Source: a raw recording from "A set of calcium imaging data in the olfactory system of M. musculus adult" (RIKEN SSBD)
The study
The authors use in vivo two-photon GCaMP imaging in adult mice to compare activity during nasal airflow and during odors at several dilutions, in sensory neurons, their axon terminals in glomeruli, and mitral/tufted cells.

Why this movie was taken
It is one of many trials in an odor series. The mouse is tracheotomized, with artificial sniffing at one cycle per 0.6 s (inferred). GCaMP3 reports calcium in mitral/tufted cells, probably dendrites in glomeruli (inferred). The odor is ethyl hexanoate 1:100 (inferred from a file label), given for 12 s. Stimulus times are not recorded; onset at about 55 s is inferred from other trials, so offset would be near 67 s. Both panels show the same 390 x 24 µm strip, 0.66 µm per pixel. Top: fluorescence, gray. Bottom: dF/F against the mean of 48-53 s, blurred by 4 µm; black no change, red +30%, yellow +80%, white +150% or more, blue -25%, cyan -50%. There are 284 frames, 0.098 s apart, each the mean of 3 scans, covering 48.0-75.9 s of an 81 s recording. Motion and bleaching are not corrected, and detector offset is not subtracted.

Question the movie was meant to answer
Does mitral/tufted calcium change around the odor exposure, where in the strip, with what timing, and is there any relation to the sniff cycle?

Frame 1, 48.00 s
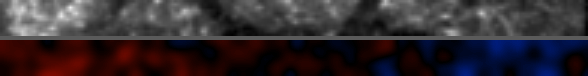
Mitral and tufted cells, the olfactory bulb's output neurons, are at rest before the odor. Each usually sends one apical dendrite into one glomerulus, where its tuft receives glutamate from axons of sensory neurons sharing one receptor type. Local interneurons around and within glomeruli restrain both the axon terminals and the tufts, so output can rise or fall with odor. Sensory neurons may also respond to airflow itself, and drawn air arrives here about every 0.6 s.

GCaMP3 fills a fine, mottled neuropil, broken into several territories tens of micrometres to over 100 µm wide by darker gaps. These are probably dendritic tufts in neighbouring glomeruli, with the gaps holding unlabelled interneuron bodies or vessels. The brightest territory, at one end, may have more indicator, more resting calcium or better focus; raw brightness cannot separate these.

Calcium signal is slightly above its pre-odor mean in that territory and its neighbour, and slightly below it in the territory at the far end. Because this frame belongs to the baseline window, these mild opposite deviations are probably sniff-related or spontaneous fluctuation, or slight tissue movement. Ethyl hexanoate will test which glomeruli depart from this state, and whether sniff-locked activity changes with them.

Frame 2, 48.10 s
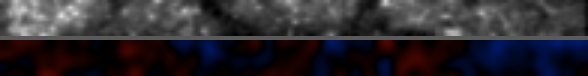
The mitral and tufted cell tufts stay in the pre-odor state, with no glomerulus-wide response in this tenth of a second. The brightest territory and its neighbour decline together, from about 8% and 5% above their pre-odor mean to about 2-3%, while weaker rises and dips rearrange in smaller patches in the middle of the strip. A fall shared by whole territories is larger than photon noise, which adds only about 1% to a territory's average; noise better explains the small patches.

The step is about a twentieth of the resting signal, so no tuft has to clear all its calcium in 0.1 s. GCaMP3 follows falling calcium over a few hundred milliseconds (222 ms decay in beating heart cells [PMC4630588]), and a small dip in tonic activity could look like this. A sniff-related decline therefore remains plausible, and a slight focus change remains possible.

The far-end territory stays about 4-5% below its pre-odor mean in both frames. That could be slightly lower resting calcium, a trough of the sniff cycle or a small focus shift. Two frames cover only about a third of one sniff, so none of these can be excluded yet.

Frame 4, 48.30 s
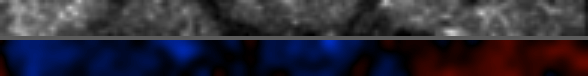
The mitral and tufted cells are still in the pre-odor state, but their signal now shifts coherently across whole territories. Over 0.2 s the brightest territory, its neighbour and the middle tufts slide to about 5-8% below their pre-odor mean, while the far-end tufts rise from about 4% below it to 7% above. This far-end reversal rules out steadily low resting calcium there, and such broad change makes photon noise alone a poor explanation.

Sniff-driven activity is the leading explanation. In other olfactory bulb recordings, rhythmic airflow over the nasal lining entrains sensory axons and output cells, and tufted and mitral cells can prefer different parts of the cycle [PMC7378796], so one group can decline as another rises. These steps are small enough for GCaMP3 to follow.

The alternative is tissue tilt or a focus shift from pulse or breathing, which could also give opposite changes at the two ends. The fine neuropil does not move sideways by more than about 0.1-0.2 µm, which argues against lateral movement but cannot exclude a change in depth. Repetition every 0.6 s, with a fixed delay between territories, would favor the sniff.

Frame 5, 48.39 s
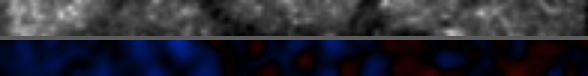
The mitral and tufted cell tufts drift back toward their pre-odor level, so the opposing shift between the two ends was brief and not the start of a sustained response. The far-end tufts lose most of their slight excess within 0.1 s, leaving weak rises and dips in patches smaller than a glomerulus. The middle tufts recover to a similar mixture, while the brightest territory and its neighbour stay about 4-5% below baseline.

The far-end loss is only about 6% of the resting signal, so it needs a modest fall in tonic calcium and is not too quick for GCaMP3. The neuropil keeps its sideways position to within about 0.1-0.2 µm, which gives no support to lateral movement; a small depth change is still possible. The ends may be passing through different phases of one sniff, with the far end already past its peak while the brightest territory climbs out of its trough. With only about 0.4 s seen, less than one sniff, rhythm cannot yet be tested.

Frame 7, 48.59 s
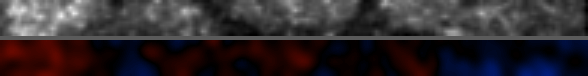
The mitral and tufted cell tufts in the brightest territory swing from slightly below their pre-odor level to about 8% above it within 0.2 s, while the far-end tufts sink about 4% below theirs. The middle territory rises more weakly, to about 2%, and the brightest territory's neighbour recovers from its dip only to about baseline.

This opposition between the two ends resembles the state at 48.00 s, one inferred sniff cycle earlier, with the reverse arrangement near 48.30 s. That is what a 0.6 s rhythm would produce, so the sniff explanation gains ground. Airflow may be driving sensory neurons that excite the brightest glomerulus, with the far-end glomerulus at another phase; a rise and fall of this size within a cycle is plausible for GCaMP3 riding on tonic calcium. If the mouse breathes through a tracheotomy, its own breathing need not match the artificial sniff, but it could still tilt the tissue. One return does not establish a rhythm.

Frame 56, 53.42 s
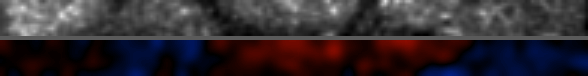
The mitral and tufted cells have cycled steadily through about eight sniffs without odor, each glomerulus keeping its own phase. The brightest territory swings about 7% either side of its mean every 0.60 s. The middle tufts follow almost in step, and the far-end tufts swing about 5%, peaking about 0.23 s after the brightest territory. The neighbour shares the early phase but also has a slower bout, reaching 15-18% above baseline between 51.0 and 51.8 s. The territory just before the far end barely follows the sniff; its one clear event is a rise to about 11%, over 20% at its core, near 53.0-53.1 s.

Movement now explains this poorly. The far end lags by less than half a cycle, where a see-saw tilt would give exact opposition; sideways displacement at the sniff rhythm is below 0.1 µm; and each territory brightens as a whole. Airflow is probably driving differently timed sensory input, shaped by local inhibition. In other work, airflow mechanosensation and sniff-locked sensory axons supply this basic rhythm [PMC7378796]. Locked depth change is not fully excluded. The slower bouts look spontaneous, and no sustained response has appeared.

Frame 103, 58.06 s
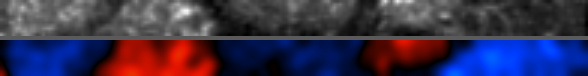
The mitral and tufted cells have responded to what is probably ethyl hexanoate, first with broad excitation and then with a glomerulus-specific mixture of excitation and suppression. Near 55.0-55.1 s the territory before the far end begins a rise to about 60% at 56.0 and 56.7 s, well over 100% at its core. The brightest territory jumps on the same sniff, peaks at about 33% and 44% on the first two sniffs, then fades and is suppressed from about 57.3 s. The far-end tufts show two small peaks of about 14% before dropping below baseline from 56.2 s, to about -20% by 57.3 s. The middle tufts lose their due peak at once and stay about 5% low. The neighbour, already cycling upward since 53.9 s, is held high.

The odor probably drives sensory axons to several glomeruli at once, with inhibition or reduced sensory input following within two sniffs. In other recordings, suppressed calcium in these dendrites usually accompanied reduced glutamate input [PMC8059884].

Between 57.0 and 57.5 s the strongest response falls from about 44% to 18%, a pace GCaMP3 could follow, without matching displacement. The neighbour still rides the sniff, peaking near 30% and falling to 15%. By 58.06 s the far end is 22% down, the brightest territory 13% down.

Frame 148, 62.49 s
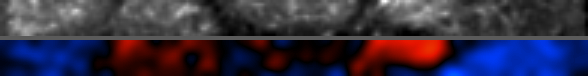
The mitral and tufted cells still hold their inferred ethyl hexanoate pattern more than 4 s later, so the drive and suppression are maintained. The brightest territory's neighbour and the territory before the far end stay excited, by about 20% and 10% on average, while the far-end tufts stay about 20% below baseline. That flat suppression argues against progressive bleaching.

The sniff rhythm now depends on each glomerulus's state. In the excited neighbour it about doubles: peaks near 25-39% alternate with troughs near 3-12% every 0.60 s, the last falling from 29% at 61.80 s to 5% at 62.20 s before a weak rebound. The territory before the far end, which barely followed the sniff before, now cycles nearly in step with it, though less regularly. In the suppressed far end the rhythm shrinks from about 5% to 1-2%. Loss of the rhythm along with tonic calcium is what reduced sensory input or inhibition would produce; rhythmic movement should have dimmed only with the tissue's brightness, by about a fifth.

The middle tufts cycle between about 8% below baseline and baseline. The brightest territory is no less suppressed, cycling between about -8% and -20%. Each inhalation probably renews sensory input. The neighbour's weak last rebound could be adaptation, but one cycle cannot show it.

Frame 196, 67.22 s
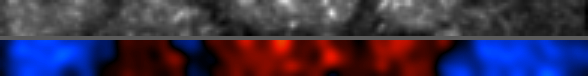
The excited glomeruli were driven strongly again late in the inferred exposure, but the tufts then missed a sniff-locked rebound. After a weak spell at about 64-65.1 s, the brightest territory's neighbour peaked at about 34%, 47% and 32% on the sniffs at 65.45, 66.04 and 66.63 s, which weakens my adaptation suggestion. The territory before the far end recovered to 25-34% over the same sniffs. The neighbour then fell to about 8% within 0.3 s and is now near 4%, when another peak was due.

The loss of that peak fits the inferred offset near 67 s, with sensory input failing to renew. The brightest territory loses its peak on the same sniff, making chance variation in one glomerulus less likely. The territory before the far end also falls, to about 11%. Meanwhile the middle tufts, whose peaks had crept above baseline since about 64.7 s, reach about 15%, possibly because inhibition eases or airflow-driven input returns. The other circuits have not reset: both end territories deepen to about 21-22% below baseline.

The brightest territory's fine neuropil also loses contrast, as it would if its most active tufts lost the most calcium. No displacement accompanies the fall, and the same fading occurs in repeat trials without movement, so a focus shift is unlikely to explain it.

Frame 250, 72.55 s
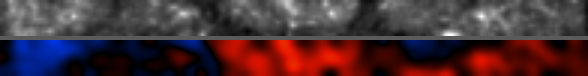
The mitral and tufted cells have left the odor pattern, about 5 s after the inferred offset, but have not simply returned to their pre-odor state. The far-end tufts change most. They stay near -20% until 67.8 s, climb through baseline near 69.2 s and have cycled between about 4% and 20% above it since 71 s, with their sniff rhythm restored. Renewed sensory input or release from inhibition, with some rebound excitation, could do this.

The brightest territory instead deepens to about 25% below baseline and almost loses its rhythm until 69.4 s, then recovers to about -10% as the rhythm returns, so each glomerulus is released on its own schedule. The territory before the far end lost its excitation by about 67.7 s and sits near baseline except along one edge. The neighbour is quiet at first, then resumes peaks of 8-14% after 70.8 s. The middle tufts rise further, peaking near 31% at 70.18 s and still cycling between about 6% and 23%. Airflow alone could sustain this.

The tissue shifts about 1 µm between 68.6 and 69.8 s. The far end was already recovering, and it rises similarly in repeat trials without this shift, so its rise is mainly physiological. The shift could exaggerate the raised edge and the middle excess. The bright structure at the strip's edge was present before odor and has regained brightness.

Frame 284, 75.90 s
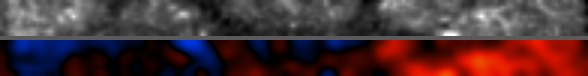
The mitral and tufted cell tufts keep cycling about 9 s after the inferred odor offset, now around levels unlike those before or during the odor. The neighbour of the brightest territory peaks at about 12% above baseline near 75.6-75.7 s, close to 15 sniff periods after its 66.63 s peak. Its rhythm therefore survives without its strong odor response, as renewed airflow-driven input would allow.

The far-end tufts again peak about 0.25 s after the brightest territory, the order seen before odor: about 27% up at 75.31 s, 15% at 75.60 s and 24% now. The brightest territory recovers across cycles, its peaks climbing from about -7% near 72.65 s to a few percent above baseline from 73.8 s, with its full swing restored. Its suppression therefore outlasted the odor by several seconds but is fading. The middle tufts peak at about 29% at 73.24 s and lose most of their excess only after 74.5 s, ending near 2%. The territory before the far end rises to about 16% in the last half second, perhaps spontaneously.

Prolonged rebound probably raises the far end. The tissue has kept its shifted position throughout this interval, so position can affect the levels but does not explain their change between cycles. The return of each territory's earlier phase argues against sniff-locked tilt.

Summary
Mitral and tufted cells carry olfactory bulb output. Their tufts receive sensory glutamate within glomeruli, while local interneurons restrain both tufts and sensory terminals. Before odor, neighbouring territories, probably glomeruli, cycled every 0.60 s: the brightest, its neighbour and the middle tufts nearly together, the far end about 0.23 s later. Near 55.0-55.1 s calcium rose abruptly in the territory before the far end, averaging about 60% and well over 100% at its core by 56.0-56.7 s, then fell by 57.5 s to a fluctuating plateau near 14%. The brightest territory peaked at about 44% on the second sniff and the far end at about 14%, before both were suppressed, to about -15% and -20%. The neighbour stayed excited with a doubled sniff rhythm. Excitation strengthened at 63.0-63.7 and 65.3-66.9 s and ended by about 67.7 s. Afterwards the brightest territory sank to -25% and recovered over several seconds, while the far end and middle rose above baseline. The odor probably combined direct sensory drive with suppression by reduced sensory input, local inhibition or both.

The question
The movie answers most of it. Calcium changes at about 55.0-55.1 s and again at about 67 s, matching the estimated 12 s. Excitation is lasting in the territory before the far end and in the brightest territory's neighbour; it is brief and followed by suppression at both ends, and the middle tufts are weakly suppressed. Three repeat trials of the same field show the same onset, early peaks, suppression and aftereffects, though the plateau's height varies. The 0.60 s rhythm is clear in four territories and keeps its phase order before and after odor. It grows with excitation and nearly vanishes with suppression, at the far end during odor and in the brightest territory at 67.2-69.6 s. Sideways movement at that rhythm is below 0.1 µm, so calcium is the better explanation. Sniff and stimulus times were not recorded and no odor-free trial was compared, so locking to airflow itself and odor causation remain strong inferences.

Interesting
1. One territory's strong early response falls from about 44% to 18% within 0.5 s near 57.2 s, then partly resurges at 65.3 s. The pace is possible for GCaMP3 and the tissue did not move. Sensory adaptation could contribute, as in habituated glomeruli [PMC4585128], but resurgence argues against simple, irreversible adaptation. The time course is certain, the cause is not. Repeats imaging sensory terminals alongside tufts would separate these.

2. The far-end tufts peak briefly, fall about 20% during odor with their sniff rhythm, and later exceed baseline by about 15-20%. This suggests tonic, airflow-driven calcium that odor removes, followed by rebound. In other recordings, suppression of these dendrites usually accompanied reduced glutamate input [PMC8059884], so inhibition need not act on the tufts directly. Confidence is high for suppression and good for the later excess, which recurs in repeats without this trial's shift of about 1.4 µm. Stopping airflow, imaging glutamate and blocking GABA receptors would test it.

3. The brightest territory's suppression deepens when odor ends, from about -10% to -25%, and its rhythm disappears for over 2 s, in repeats too. Removing odor may end a drive that was offsetting inhibition, or leave sensory neurons briefly unresponsive to airflow. Confidence is high for the event, low for the cause; varying odor duration would test it.

